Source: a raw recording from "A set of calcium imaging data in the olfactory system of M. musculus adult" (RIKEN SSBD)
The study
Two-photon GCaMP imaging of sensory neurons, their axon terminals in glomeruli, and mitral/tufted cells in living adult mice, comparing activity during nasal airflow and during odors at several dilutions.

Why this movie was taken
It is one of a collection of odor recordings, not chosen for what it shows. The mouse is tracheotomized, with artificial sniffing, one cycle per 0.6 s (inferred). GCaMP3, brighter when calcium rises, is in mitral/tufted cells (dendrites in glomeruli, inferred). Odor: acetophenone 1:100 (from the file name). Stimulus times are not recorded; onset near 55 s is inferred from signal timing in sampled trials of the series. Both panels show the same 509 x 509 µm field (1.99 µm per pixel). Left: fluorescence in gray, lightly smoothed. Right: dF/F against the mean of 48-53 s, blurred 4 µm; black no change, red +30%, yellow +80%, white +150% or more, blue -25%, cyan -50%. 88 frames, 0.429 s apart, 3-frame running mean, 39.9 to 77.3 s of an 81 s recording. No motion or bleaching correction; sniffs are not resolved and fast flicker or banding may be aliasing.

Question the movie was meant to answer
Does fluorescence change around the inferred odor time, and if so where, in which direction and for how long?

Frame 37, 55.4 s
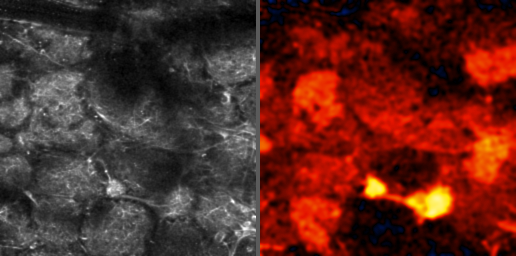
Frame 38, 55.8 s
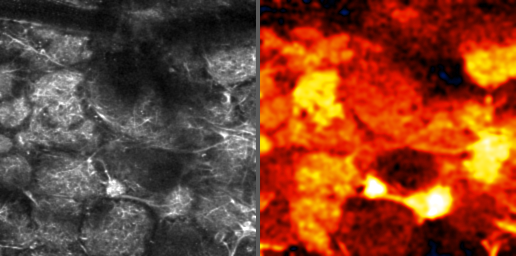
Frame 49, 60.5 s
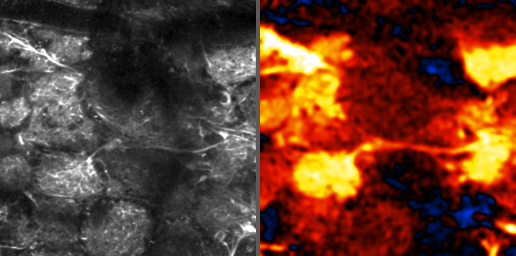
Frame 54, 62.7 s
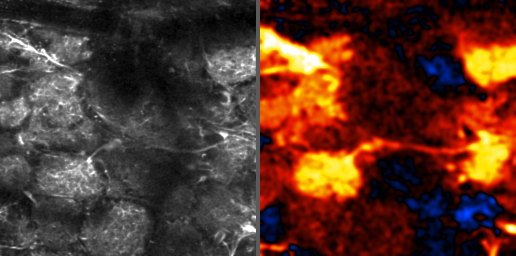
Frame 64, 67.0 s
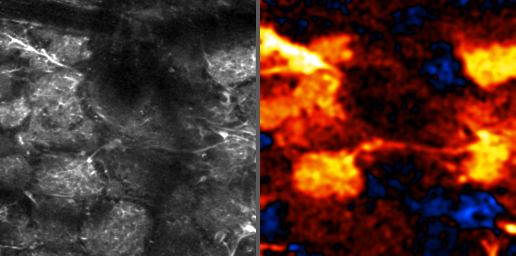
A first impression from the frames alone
A territory spared at odor onset is the one that rises latest, after the odor. Seen: at 55.4–56.7 s this territory is a dark hole with a sharp outline inside the broad excitation. It shows patchy dips during the odor (about 60–66 s), stays near baseline at the fall, then climbs within the same borders from about 70.9 s to about 20% at 77.3 s, when the movie ends. The notes treat the onset gap and the late rise separately, but the positions match. Inference: the glomerulus may be held down during odor and then released, or may receive a delayed input such as an odor metabolite or slowly cleared odor. Its climb over more than 6 s is far slower than GCaMP3 kinetics and slower than the rebound of the territory beside the upper edge glomerulus, so an ordinary post-inhibitory rebound is not enough.

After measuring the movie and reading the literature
Glomerulus quieted by odor overshoots after odor ends
In all three trials available, one small patch of a mouse's smell center that looked merely skipped by an odor was probably quieted by it, and then slowly brightened to 15-19% above its starting level in the ten seconds after the odor ended.

Limits first: this is one glomerulus in one field, one odor, three trials. Blank air, input imaging and later times are unavailable, so cause is untested.

Acetophenone excites most of this field of mitral/tufted dendrites. One lower central glomerulus looks like a dark hole at onset and a red patch after the odor. The first reader proposed they are one glomerulus, spared and then late.

The link holds in 3 of 3 trials, with imperfect borders: overlap 0.51-0.65, and the gap's centroid 14-18 um to the right. The late rise reaches 15-19% at 74-77 s, 13-15 SD above the pre-odor trace, passing half height at 71.7-72.1 s. Undivided brightness starts each trial at 0.130-0.133 and ends at 0.168-0.172. The rise therefore resets between trials; neither the choice of baseline nor slow drift makes it. Averaging over three frames blurs timing by about 0.4 s only, and the excerpt hides how the rise ends.

"Spared" is probably wrong. The mean rises slightly at onset, but the surroundings brighten strongly. I followed the glomerulus's own fine texture, which smooth stray light cannot change. At 60.5-66 s it is 0.74, 0.79 and 0.77 of baseline, every interval excluding 1; it is 0.95-1.02 at 67.4-69 s and 1.37-1.47 late. Test shifts and blur produce smaller losses, and two control glomeruli show no such loss then. Among 240 overlapping circles, only this glomerulus's circles combine the loss and the late gain in all three trials. That texture loss means less calcium is inferred.

Several measurements go against a simple story. In the first second the loss is clear in only one of three trials. The plain mean falls below baseline in two of three. In trial 4 texture starts recovering before the general fall. Suppression does not generally predict late rises, and the upper glomerulus was strongly excited yet also rises late. Nor is this territory the latest: a lower-right region recovers mainly after 74 s, while a suppressed upper patch rebounds within about a second.

Best reading: suppression during most of the odor, release near its end, and a slow overshoot of unknown origin. Rebound, network reset, a metabolite or falling residual odor remain. Acetophenone can become methyl salicylate (PMC5579037), but reported metabolite delays are 50-200 ms (PMC13684750).

The source paper was not found. Inhibited and offset responses are known in single juxtaglomerular neurons (PMC3578271), and suppressed mitral/tufted glomeruli are known (PMC8059884). What may be new is their combination in one whole glomerulus with a climb lasting seconds: a new case of known response types.

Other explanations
1. Delayed sensory drive (metabolite, or residual odor falling into a favorable range), added to or replacing rebound: about 25%. For: slow, glomerulus-specific; many circles gain late texture without earlier loss. Lead: CYP1a2 converts acetophenone to methyl salicylate (PMC5579037). Against: no input imaging; published metabolite delays are 50-200 ms (PMC13684750).
2. Slow return of airflow-driven or network tone after the odor: about 11%. For: several regions drift upward from 70 to 77 s. Against: the target rises well above its pre-odor level. Needs blank trials.
3. Artefact producing the whole sequence: about 4%. Haze can explain the positive onset mean; uneven haze can shift the gap's apparent border. Focus change is not fully excluded because texture also falls with blur (0.7 px blur, 0.88), but at 59-65 s upper and dense glomeruli stay at 1.00-1.25, drift is 0.2 px or less, no target pixel is clipped, and brightness resets between trials.
4. True sparing, no suppression: rejected for 60.5-66 s (3 of 3), but not excluded for the first second in trials 5 and 6.

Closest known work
Nearest opened: PMC3578271 (passages): juxtaglomerular neurons with INHIBITED responses and with OFF responses locked to odor offset. Same: offset-linked calcium rise in the glomerular layer. Differs: single interneurons, transient rises. Left as new, at most: one whole mitral/tufted glomerulus with suppression during odor and an overshoot lasting seconds after it.
PMC8059884 (passages): mitral/tufted calcium suppression nearly always accompanied by glutamate suppression; some slow or outlasting glutamate responses. Differs: no suppressed-then-overshoot sequence in the passages read.
PMC11908152 (passages): suppressed mitral/tufted glomeruli. Differs: no offset rise in the passages read.
PMC5579037 (passages): acetophenone to methyl salicylate changes receptor responses. Differs: no bulb time course.
PMC13684750 (passages): metabolite-driven glomeruli delayed by 50-200 ms. Differs: far shorter delay.
PMC3610170 (passages): apparent offset responses caused by sniff bursts in awake mice. Differs: sniffing here is artificial (inferred).
PMC5719977, PMC4219419, PMC5890244 (opened): nothing on offset rebound in the passages returned.

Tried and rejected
- "Suppression predicts late rise": not true across the field (tiles rho 0.03-0.05; textures 0.19-0.28 and in the opposite sense).
- "Same borders exactly": gap centroid 14-18 um to the right.
- First overlap with absolute thresholds gave Jaccard 0.19-0.45; half-level borders used instead.
- "Latest of all": others recover later.
- "Suppressed from the very first frame": shown only in trial 4.
- Pixel anticorrelation of -0.70 to -0.84 is not used as support, because the box includes the bright surround.
- Gray-panel dF/F overestimates amplitude compared with the colour scale; quoted dF/F is colour-decoded.
- Processing: the 3-frame running mean limits timing to about 0.4 s but cannot make a rise over 6 s. The 48-53 s baseline sets the zero of dF/F only; undivided gray brightness shows the same rise. The 4 um blur affects borders in the colour panel. The excerpt ends at 77.3 s and hides the rise's end. Detector offset was not subtracted, so absolute percentages are uncertain.

